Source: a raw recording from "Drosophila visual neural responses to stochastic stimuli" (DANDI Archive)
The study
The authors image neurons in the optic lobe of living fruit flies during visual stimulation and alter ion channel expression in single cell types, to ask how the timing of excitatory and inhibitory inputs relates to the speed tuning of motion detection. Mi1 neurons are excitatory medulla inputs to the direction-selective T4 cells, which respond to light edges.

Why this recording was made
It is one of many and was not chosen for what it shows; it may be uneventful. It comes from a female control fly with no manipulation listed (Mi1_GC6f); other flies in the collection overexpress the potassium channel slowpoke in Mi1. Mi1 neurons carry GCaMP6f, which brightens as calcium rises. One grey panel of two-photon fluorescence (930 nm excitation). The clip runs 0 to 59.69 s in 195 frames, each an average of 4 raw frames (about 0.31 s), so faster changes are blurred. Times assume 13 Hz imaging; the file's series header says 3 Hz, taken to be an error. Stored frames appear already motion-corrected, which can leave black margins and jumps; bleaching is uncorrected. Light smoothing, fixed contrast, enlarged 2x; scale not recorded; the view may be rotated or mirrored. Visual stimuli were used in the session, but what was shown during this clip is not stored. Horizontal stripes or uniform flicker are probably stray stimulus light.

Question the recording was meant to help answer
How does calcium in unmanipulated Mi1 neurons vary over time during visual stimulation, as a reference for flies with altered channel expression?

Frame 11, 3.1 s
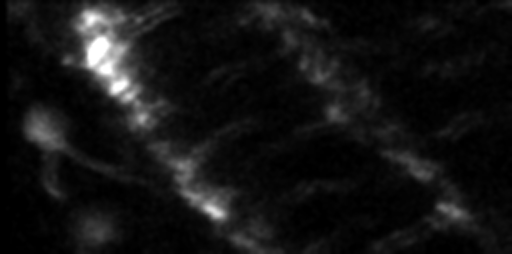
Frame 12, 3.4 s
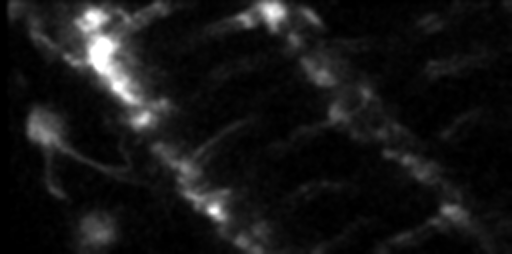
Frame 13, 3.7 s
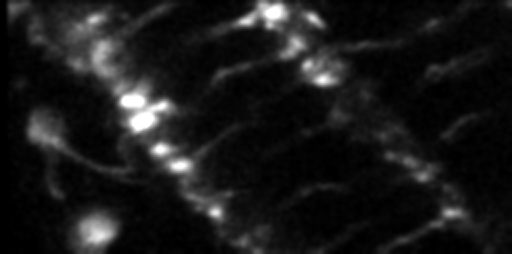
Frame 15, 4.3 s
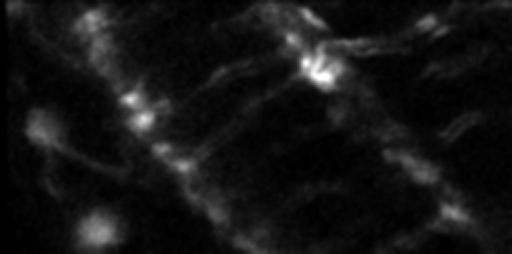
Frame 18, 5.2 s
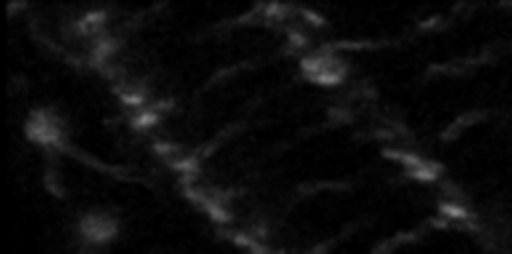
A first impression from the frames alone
Middle columns alternate with the columns on both sides of them, and light onset repeats the flank pattern. Seen: at 2.8-3.4 s the end group and a separate spot farther along rise while the small arbors between them stay dim. At 3.7 s those small arbors flare as the end group falls. At 12.3 s the small arbors are bright and the far spot is dim; at 12.9 s the end group and the far arbors are bright and the small arbors are dim. At 14.5 s light onset again raises both flanks and leaves the small arbors weak. The earlier notes describe a sweep out and back, which does not explain why both flanks share a phase. Inference: the middle columns may inhibit, or be inhibited by, their neighbours, as in centre-surround antagonism. A pattern with light and dark bars could produce the same alternation.

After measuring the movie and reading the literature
Fly visual columns light up, then nearly reversed
In one fly, neighbouring visual columns lit up at different moments in two brief events, and the second ran mostly in the reverse order, which fits an unrecorded moving stimulus better than columns silencing each other, although weak inhibition could not be ruled out.

What cannot be tested comes first: the stimulus, the columns' receptive fields, order at raw frame rate and the effect of blocking GABA. The result rests on one pair of events in one fly.

Mi1 cells repeat once per visual column, so a row of their arbors reads out a strip of visual space. The first reader saw middle arbors alternate with both flanks and suggested mutual inhibition. In event 1 that pattern is real: A and D rise together at frames 10-12, then B and C flare at 13-14. In event 2 A is bright at 38-41 while D is flat, and they share only the peak at 42-44. At light onset B rises with the flanks; only C is weak. So one of two events shows the clean pattern.

The second event is mostly the first reversed. Among 78 pairs of spots, 40 reverse, 11 keep their order and 27 tie; excluding A0 and E it is 33, 1 and 21. My earlier map test had left out A0. With it included, the reversed match is 0.73 against 0.20 forwards, and 0.63 against 0.35 after common components are removed, above all 246 controls. A0 itself is early both times, A has an extra ramp, and D does not fire again after B/C in event 1. A stimulus passing one way and back is an inference from order (about 75%); stationary flashes at successive places remain possible.

Evidence on inhibition is mixed. Against it as the main cause: C stays above baseline while the flanks are active in event 1, and inhibition alone does not predict reversal. But two arguments I first used are weak. Flank-C correlation in light is positive (0.52) only because of shared drive; with that removed it is near zero (A-C -0.10, interval -0.26 to 0.16). The mock suppression test shows that added inhibition would be seen, not that none exists. In quiet dark, partial C-D is -0.63 and B-D -0.21, while A-C is +0.29; raw C-D is -0.17 with an interval including zero. This used 24 frames and regressors that may carry the same columns, so it is a lead only.

No event was found in 5 other movies, which mostly lack the dark phase. Unfiltered traces in 4 of 5 do contain some negative pairs; filtered ones contain none.

Excerpting hides the stimulus and 0.31 s averaging can turn a sweep into blocks or flashes into a sweep. Clipping hides true peaks. Motion is small.

The source paper could not be opened. Nearest opened is PMC13211874, which measured localised Mi1 receptive fields. What is left as new is one fly's firing order, an expected consequence of such fields.

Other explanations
1. Inhibition between columns as main cause (about 10%).
Against: in event 1 C stays at +0.35 to +0.41 while A and D are active; light-period correlations are all positive, 6 of 6 block pairs, 0.45-0.85.
For, or weakening that: with shared drive (E, M5a-d) regressed out in light, A-C is -0.10 [-0.26, 0.16], B-C -0.02 and C-D -0.06, so the positive flank-C correlation is explained by shared drive and does not argue against weak inhibition. In quiet dark, raw C-D is -0.17 [-0.47, 0.30] and partial C-D is -0.63 [-0.77, -0.36], partial B-D -0.21 [-0.58, -0.11], but partial A-C is +0.29 [0.06, 0.65]. Those are 24 frames with 5 regressors that may include the same columns' own M5 terminals, which can create negative values; 2 of 6 pairs negative, chosen by no prior plan. Single spots at rest also reach -0.43 (B2s-D2). The mock suppression shows only that ADDED inhibition of 0.1-0.2 of A would be visible; it does not bound inhibition already present. Regressing C on A and D in light gives +0.08 and +0.05, again mixed with shared drive.

2. Separate stationary flashes or patches (about 12%): the blocks switch abruptly, and 0.31 s averaging could make a series of flashes look like a sweep, or a sweep look like blocks.

3. Motion, focus or clipping (about 2%): small shifts, stable soma texture.

4. Spontaneous activity (about 1%): not formally excluded.

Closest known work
Nearest opened: PMC13211874 (passages). Mi1 with GCaMP6f has localised receptive fields with a fast ON and slow OFF part; C2 silencing altered timing but not spatial structure; it suggests C2 may establish inhibitory centre-surround organisation, citing Arenz 2017 (not opened). Same: Mi1 calcium and localised fields. Differs: known stimuli and aligned averages, not simultaneous neighbouring columns. Left as new: only this one fly's order in two events, which is expected from localised fields.

PMC8371135 (opened, passages): bar receptive fields with surrounds in Tm9 and CT1; different, OFF-pathway cells.

PMC8967382 (opened, passages): L1-L3; opposite-sign ROIs attributed to receptive fields outside the screen. Relevant by analogy to weak C.

PMC6079023 (not opened; abstract): Mi1 calcium falls on optogenetic stimulation of L1, no column alternation.

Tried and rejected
Forward repetition of event 1 (r 0.15-0.30 raw against 0.73-0.79 reversed). Motion or focus artefact. M5b's dip to -0.4 as a surround effect (starts at frame 4, before A rises at 10). Positive light correlation as evidence against inhibition: withdrawn, as shared drive explains it for C. Mock suppression as a limit on real inhibition: withdrawn. Nine-frame window counts of negative pairs (up to 23% below -0.5 in other movies without high-pass). Stray light as a stimulus clock: left margin rises from 113 to 194 at frame 14 and to 251 at frame 42 along with tissue brightness, so scatter is not separable.

